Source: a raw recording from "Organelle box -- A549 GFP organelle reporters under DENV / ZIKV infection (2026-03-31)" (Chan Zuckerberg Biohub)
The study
Live A549 human lung adenocarcinoma cells, each well carrying one GFP-tagged organelle marker, were imaged in 3D every 6 h on a spinning-disk confocal, in two uninfected wells, one Dengue-infected well and one Zika-infected well. The collection allows organelles and cell shape to be compared across these conditions.

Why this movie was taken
It is one field of uninfected control well B1, one of 18 uninfected fields with this marker, and was not chosen for what it shows. Left: GFP-tagged SEC61B, a marker for endoplasmic reticulum, as a maximum projection that may not span the whole cell depth (gamma 0.7; the brightest parts can saturate). Right: label-free phase of the same field, one plane. Scale 0.352 µm per pixel; fluorescence is reduced in size. There are only 4 frames, at 0, 6, 12 and 18 h after the first frame; cells can move, divide or detach unseen between them. Filming began a few hours after virus was added to the infected wells. Bleaching, drift and focus were not corrected. Nuclear and membrane predictions are not shown.

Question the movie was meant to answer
Without virus, what do the distribution and brightness of the SEC61B signal, and the shape, number and position of the cells, look like at each time point, as a baseline for the infected wells?

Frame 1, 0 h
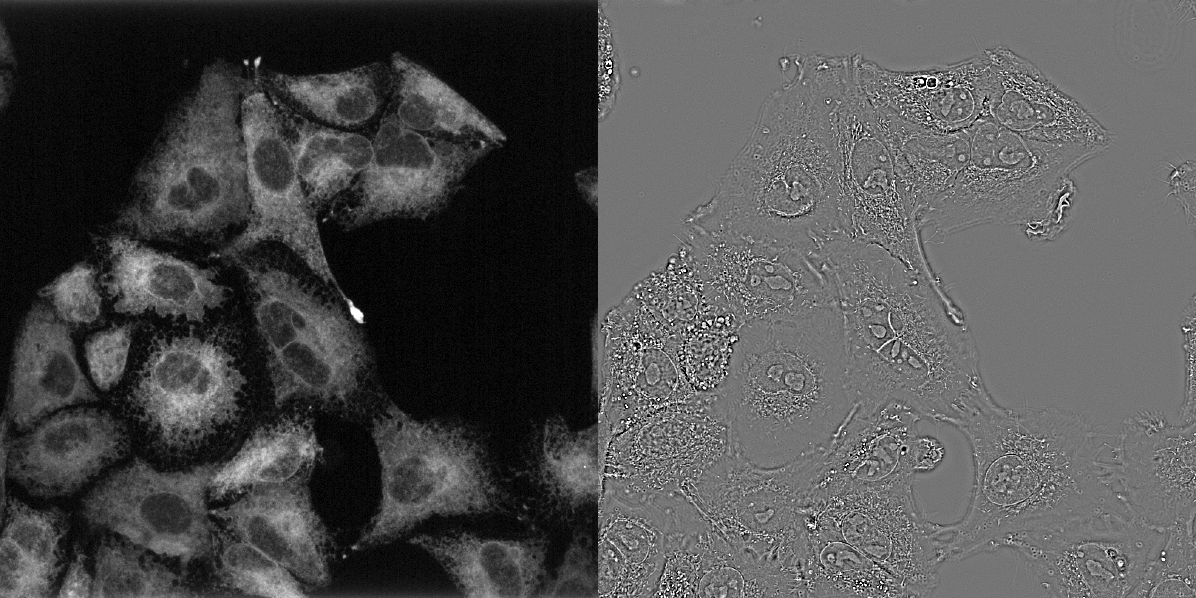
These A549 cells, an epithelial line from lung adenocarcinoma, carry GFP on SEC61B, a small tail-anchored subunit of the Sec61 translocon, the channel through which new secretory and membrane proteins enter the endoplasmic reticulum. The tag therefore maps ER membrane, which is continuous from nuclear envelope to peripheral tubules. In other work, flaviviruses such as Zika remodel this membrane into replication sites (PMC7708840); these uninfected cells show how it looks without virus.

The cells form a partly confluent, well-spread sheet with open space over roughly 30% of the field. Their ER is densest around the nucleus, probably as stacked or sheet-like membrane, and loosens outward into a lacy tubular network, while thin rims mark nuclear envelopes. One broad, flat cell keeps its ER in a ragged-edged central mass; phase shows its cytoplasm continuing past that edge, so its thin margin is ER-poor rather than empty space. Brightness differs between neighbours, from differences in expression, cell thickness or both. One cell at the sheet's edge holds two large nuclear profiles and a small one, divided by envelope, so it is multinucleate or deeply lobed, possibly after an earlier faulty division; a cell cut by the field's border also looks binucleate, and others have lobed nuclei. Another cell extends a thin process ending in an intensely bright bulb, probably a retracting tail with compacted ER, though one frame cannot show its direction. A neighbour pushes an ER-free ruffle into the open inlet, so this edge is already exploring.

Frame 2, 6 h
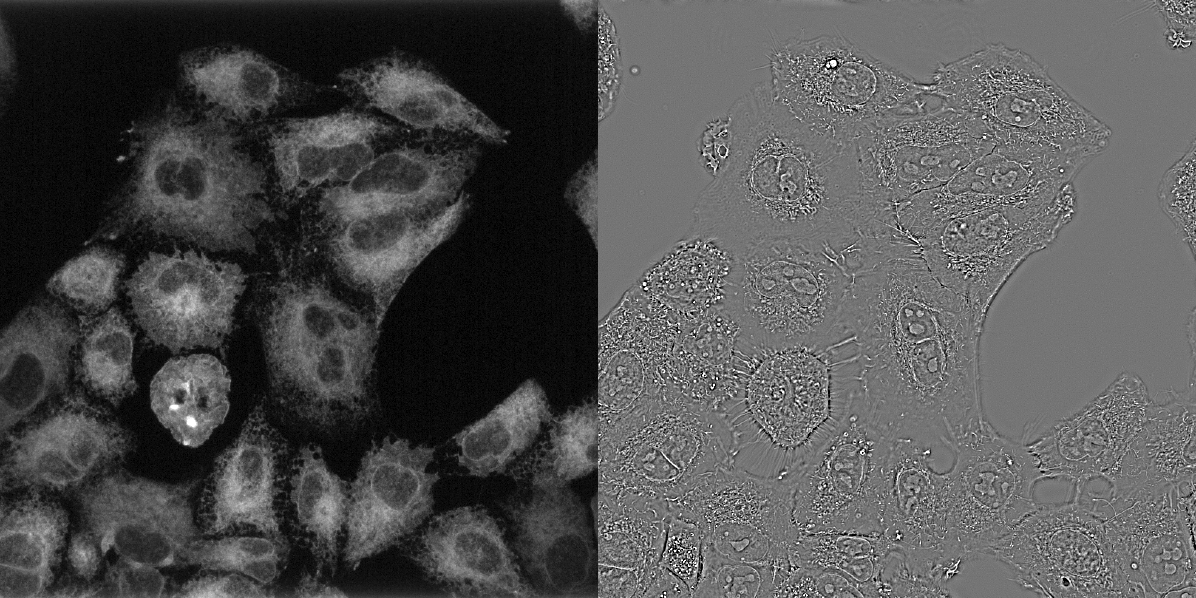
The sheet rearranges substantially while most cells keep the same ER layout, dense around the nucleus and lacy outward. Cells now occupy much of the gap that lay inside the sheet's lower part, by spreading, migration or unseen division, and open space falls from about 30% to 25% of the field; six hours is too long to trace each cell.

Near the former position of the broad, flat cell, a compact cell has pulled in its margin, leaving radial retraction fibres in phase. It may be that same cell, although the ragged-edged cell beside it is another candidate. The compact cell is probably in mitosis, near metaphase: a plate-like band in phase lies midway between two ER-free pits about 8 µm apart, with fine striations on both sides, and its ER has lost the lacy periphery and nuclear rim. In dividing RPE-1 cells, GFP-Sec61β is likewise excluded from the spindle (PMC9066052). Its few intensely bright ER clumps are not explained by this, and without a chromosome marker stress remains possible.

The multinucleate cell persists. Its two large nuclei abut at one partition in phase, with ER bright along it, and the small profile lies beside one of them, which favours separate nuclei over one lobed nucleus. The bright bulb is gone, consistent with tail retraction, though it could have been shed; a cell still tapers thinly along the same free edge. ER brightness in most cells is broadly unchanged.

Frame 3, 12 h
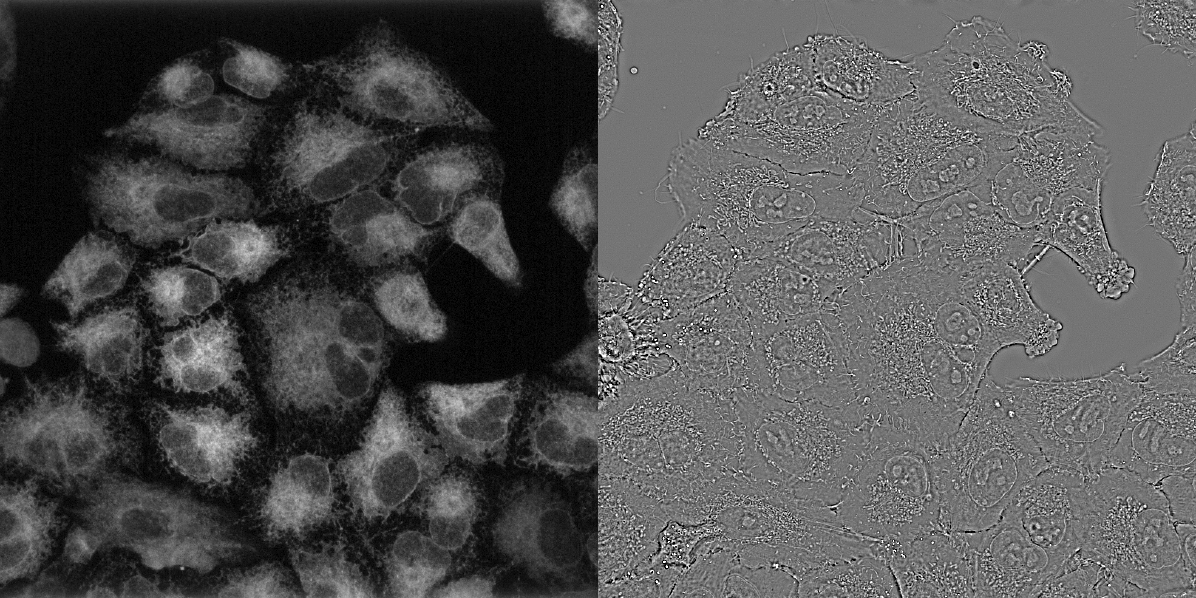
The sheet has become more crowded and is advancing into the open space, which shrinks from about 25% to 14% of the field while visible cells rise from about 30 to 40, probably through migration and some unseen divisions. Two small cells push blunt protrusions past the concave free edge; phase shows ruffled or blebbing tips, consistent with actin-driven exploration, and ER stops a few micrometres short of those tips. A thin, straight strand about 14 µm long crosses the notch beside them, perhaps a retraction fibre or a remnant bridge if they are sisters. At the top of the sheet, two small adjacent cells lie where one cell lay before, and another bright pair sits with nuclei side by side; both pairs could be new sisters, though this sampling cannot prove it.

The compact cell with clumped ER is no longer recognizable. Cells with ordinary lacy ER occupy its area, including two similarly bright neighbours, one with a small extra nuclear profile. This fits completion of the suspected mitosis, but displacement or detachment remains possible. Another cell at the field's edge is now rounded with radial fibres.

The multinucleate cell survives with its two large nuclear profiles pressed to the side facing the inlet, opposite a broad ER mass. The small, micronucleus-like profile, earlier beside one large nucleus, now sits in the cleft between the two, which supports separate, mobile nuclei. Many cells concentrate ER beside the nucleus, several around a small dark centre, perhaps the centrosome–Golgi region.

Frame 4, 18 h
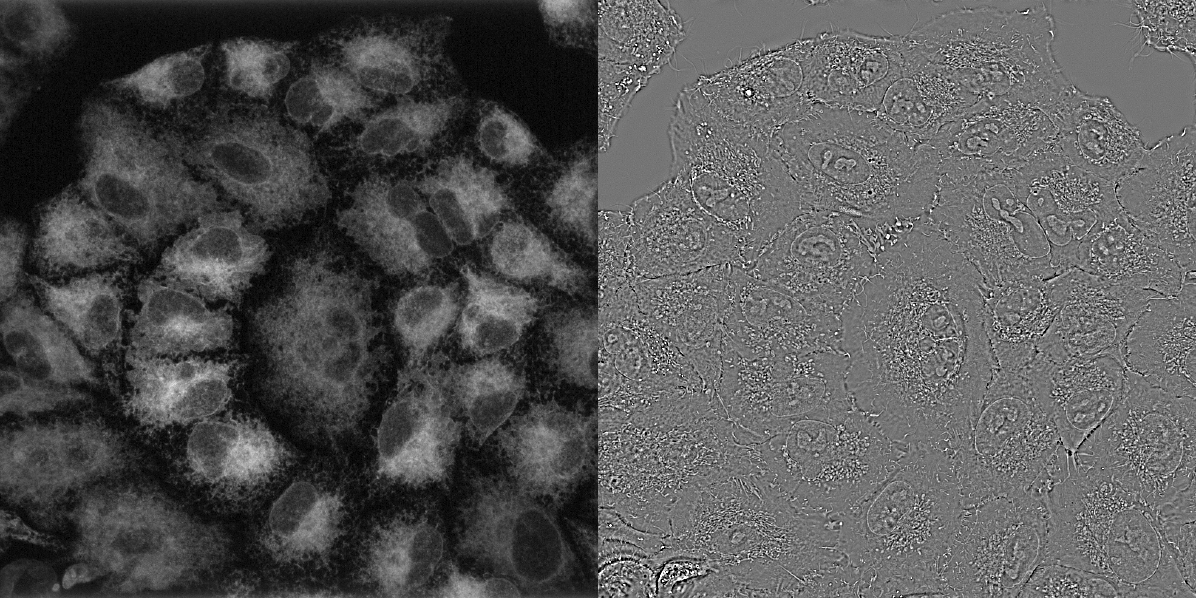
The sheet closes its inlet between 12 and 18 h and joins the cells opposite, so ER-filled cytoplasm now occupies the former gap and open space drops from about 14% to 5% of the field, mostly toward the upper corners. The ruffled protrusions at its edge are gone, consistent with contact inhibition of locomotion, described in other cells (PMC3773336), although the meeting itself fell between frames. Visible cells rise only slightly, to just over 40, so spreading and migration probably did much of the closing, with unseen divisions possible.

The multinucleate cell is now enclosed by neighbours. Its clustered nuclei remain off-centre, with the broader ER mass still on the same side as at 12 h, but ER now also overlies the nuclei and borders their far side, so their rims are less distinct. Phase shows its cytoplasm continuing into the ER-poor margin.

Most cells keep perinuclear ER, often denser on one side, and a lacy periphery; ER signal is at most modestly dimmer than at the start, which expression, cell thickness, focus or bleaching could explain. A dim, rounded body at the lower left corner could be mitotic or dying, beside a small, bright, granular one. The uninfected baseline is therefore a crowding, moving sheet with stable ER organization but occasional rounded and multinucleate cells.

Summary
SEC61B belongs to the Sec61 translocon, where new secretory and membrane proteins enter the ER, so its GFP tag maps that membrane through an uninfected epithelial sheet. At 0 h the sheet is loose and gapped. Its cells keep dense ER around the nucleus and a lacy network outward, with ER-poor margins in the flattest cells. By 6 h many cells have rearranged and the lower gap has largely filled. One compact cell with radial retraction fibres has ER-free pits on either side of a plate-like band, so it is probably in mitosis; it is no longer recognizable at 12 h, when several close pairs of small cells could be new sisters. At 12 h two cells push ruffled or blebbing protrusions into the remaining inlet, and by 18 h cells occupy that inlet. Open space falls from about 30% to 5% of the field through some mix of migration, spreading and unseen divisions. A multinucleate cell survives throughout while its nuclei shift position. The ER keeps its basic plan as cells move and crowd, probably because its tubule network is continually rearranged, as shown in other cells (PMC8355327).

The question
The movie answers this partly. All four frames show the baseline distribution: perinuclear ER, visible nuclear rims and a lacy periphery, with exceptions such as the bright bulb at 0 h, the compact cell at 6 h and rounded cells at 12 and 18 h. Brightness varies between neighbours. The median over ER-covered area falls by about 14% in 18 h, but flatter cytoplasm enters that area, and bleaching and focus are uncorrected; a control field in the other well stayed nearly level, so no biological trend can be claimed. Visible cells, counted by eye with those cut by the border, number about 27, 30, 40 and 42, or 22, 24, 31 and 34 without most border cells, and they become more closely packed; 12 and 18 h show the inlet filling. Division cannot be separated from migration into view, and most cells cannot be traced. One field cannot represent all controls or establish any viral effect.

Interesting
1. The multinucleate cell persists for 18 h without visibly dividing, and its small extra nuclear profile is present from 0 h. It is not alone: at least one other cell holds two nuclei from 6 to 18 h, and at 12 h another carries a small extra profile. They may have failed cytokinesis or missegregated chromosomes. I am fairly confident that it is multinucleate, but unsure of the cause. A DNA label, lamin staining and imaging every few minutes would test this.

2. Many cells gather ER on one side of the nucleus, and a rough measure of one-sidedness around hand-marked nuclei is higher from 6 h onward than at 0 h. Crowding or migration polarity could position ER through microtubules. This matters for the infected wells because flaviviruses also concentrate ER beside the nucleus (PMC10754076). My confidence is low to moderate, because cell thickness also brightens a projection. Volumetric ER measurements, centrosome and Golgi markers, plating at different densities and brief nocodazole treatment would test it.

3. The compact cell at 6 h has intense ER clumps without infection. Metaphase is the best explanation for its plate, paired ER-free pits and retraction fibres, and GFP-Sec61β is excluded from the spindle in other dividing cells (PMC9066052). However, a rounded cell with a plate in another field of this well has one clear ER-free zone and no such clumps, so stress cannot be ruled out. Its frequency matters because such cells could be mistaken for viral remodelling. Chromosome and caspase reporters with faster imaging would separate these explanations.

